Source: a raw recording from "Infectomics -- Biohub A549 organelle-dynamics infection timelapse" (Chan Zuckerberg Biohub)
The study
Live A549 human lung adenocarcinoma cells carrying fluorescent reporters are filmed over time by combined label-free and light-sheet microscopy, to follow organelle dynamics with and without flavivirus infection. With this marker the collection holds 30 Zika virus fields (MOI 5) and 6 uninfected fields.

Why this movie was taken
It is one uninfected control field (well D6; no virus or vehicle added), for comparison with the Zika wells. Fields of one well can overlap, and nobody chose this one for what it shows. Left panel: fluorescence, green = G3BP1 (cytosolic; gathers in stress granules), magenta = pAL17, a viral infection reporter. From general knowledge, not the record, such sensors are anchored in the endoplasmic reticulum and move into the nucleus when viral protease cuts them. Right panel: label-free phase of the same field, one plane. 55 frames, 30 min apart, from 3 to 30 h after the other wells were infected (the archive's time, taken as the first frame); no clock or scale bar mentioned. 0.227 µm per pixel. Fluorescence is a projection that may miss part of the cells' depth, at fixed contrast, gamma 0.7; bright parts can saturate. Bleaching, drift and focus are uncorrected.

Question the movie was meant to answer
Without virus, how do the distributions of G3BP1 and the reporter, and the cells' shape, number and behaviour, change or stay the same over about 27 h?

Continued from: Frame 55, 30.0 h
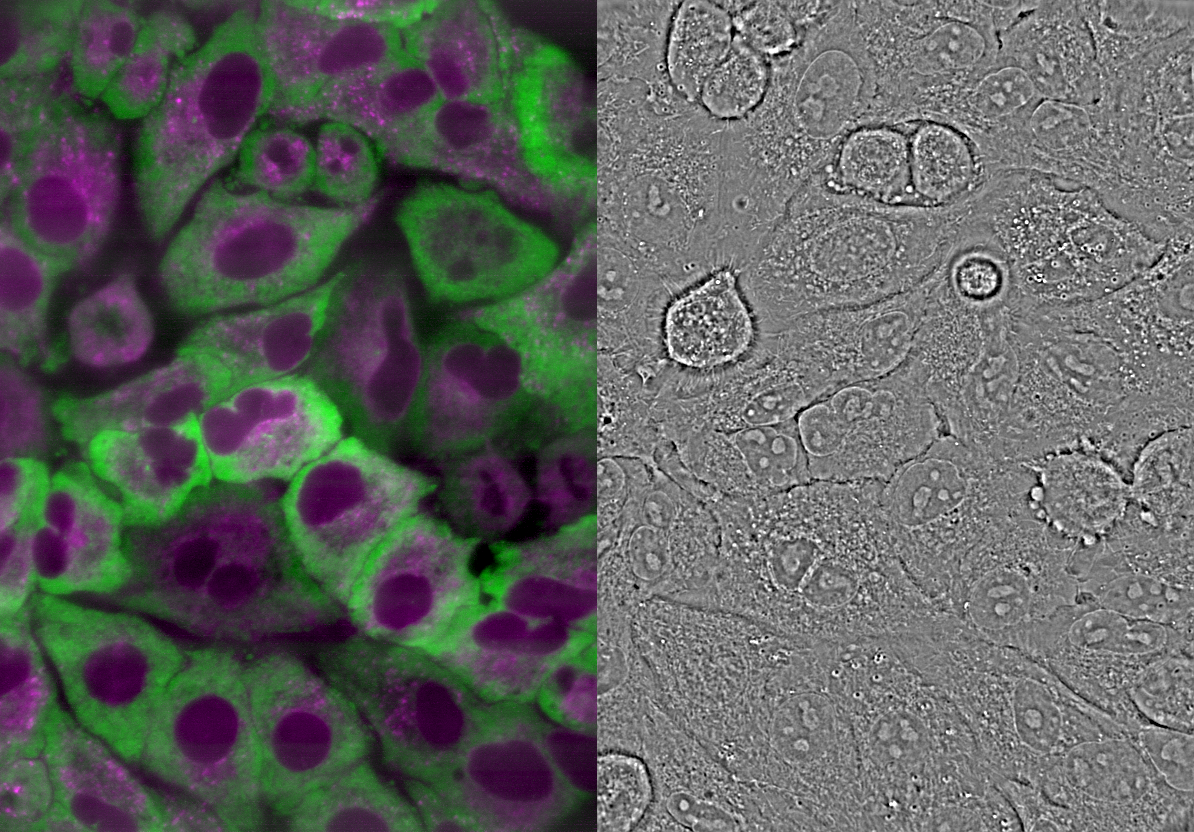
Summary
Without virus, these A549 cells grow, migrate and fill their layer while both sensors stay near baseline. Soluble G3BP1 fills the cytoplasm; the reporter forms perinuclear clusters and puncta, probably on ER or related membrane. At 3.0 h the layer is patchy. Ruffling cells advance into free space and nearly close the central gap by 11.0 h, although mitotic rounding briefly reopens it.

Divisions recur from 3.5 h through 30.0 h, sometimes in bursts, as around 9.0 and 22.5 h. Cells usually go from an intact nucleus to rounding or cytokinesis within about an hour, then respread as nuclei re-form. Mitosis redistributes the sensors: reporter enters the former nuclear area at envelope breakdown, then G3BP1 fills the spindle zone around a dark chromosome plate while reporter stays outside (15.0, 17.5, 27.0 h). Rounded cells often look dim, probably partly because cytosol leaves the imaged depth. One small vesicle-filled cell loses most of its G3BP1 signal by about 15 h, blebs at 24.0 h and condenses by 25.0 h, probably through apoptosis; its corpse remains at 30.0 h.

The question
The movie answers this clearly for patterns in this field, but only partly for amounts. G3BP1 stays mainly diffuse, with no clear stress granules, and no interphase nucleus shows sustained reporter filling (3.0, 12.5, 21.0, 30.0 h). The typical nucleus carries about 0.8 to 0.9 of the reporter signal around it from start to end, whereas in one Zika field many nuclei are brighter than their surroundings, some 3- to 5-fold; G3BP1 spots show no lasting rise here but roughly double in that field at their peak. Small puncta, including specks in the bright pair's daughters, limit certainty. Reporter clusters disperse, regather and briefly mix during mitosis (12.5, 15.0, 30.0 h). Cells become more crowded: visible nuclei rise, by eye, from roughly 25 to over 40, through division and perhaps migration. Shapes change with spreading and rounding. Bleaching, drift and limited depth prevent firm statements about levels, and abrupt brightness shifts near 8.5 and 17.5 h occur at nearly the same time in other fields, so they come from imaging; one field cannot give rates of division or death.

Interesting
1. The bright pair's descendants carry lobed nuclei that reshape between divisions (12.5, 21.0, 30.0 h). The lobing is clear, its cause uncertain: crowding by perinuclear membrane, weak lamina, segregation errors or high G3BP1 expression. Lineage tracking with H2B and lamin reporters, plus graded G3BP1 expression, would separate these.

2. The central cell with two abutting nuclei stays in interphase throughout while neighbours divide. It is probably binucleate after failed cytokinesis and perhaps arrested, though a long cycle is equally possible. Two nuclei need not prevent mitosis: the large upper-right cell, seen whole in an overlapping field, has two nuclei, rounds at 26.5 h, is cleft at 27.5 to 28.0 h and then appears to rejoin as one cell with several nuclei. A membrane label would confirm both readings; FUCCI, p21 or p53 staining and longer filming would test arrest.

3. The vesicle-rich cell's G3BP1-poor rosette resolves into fewer compartments by 11.0 h, fades between about 17.5 and 21.0 h, and returns as distinct lobes by 22.5 h. Phase shows nucleoli in one, so some are probably nuclear lobes shifting through the imaged depth, others perhaps vacuoles or lipid droplets; confidence is moderate. Its smaller vesicle-filled partner is the cell that fades and dies, so the vesicles may mark unhealthy cells, though two cells cannot show this. DNA, lamin, lipid and endolysosomal dyes would identify the compartments, and a death marker would test the link.

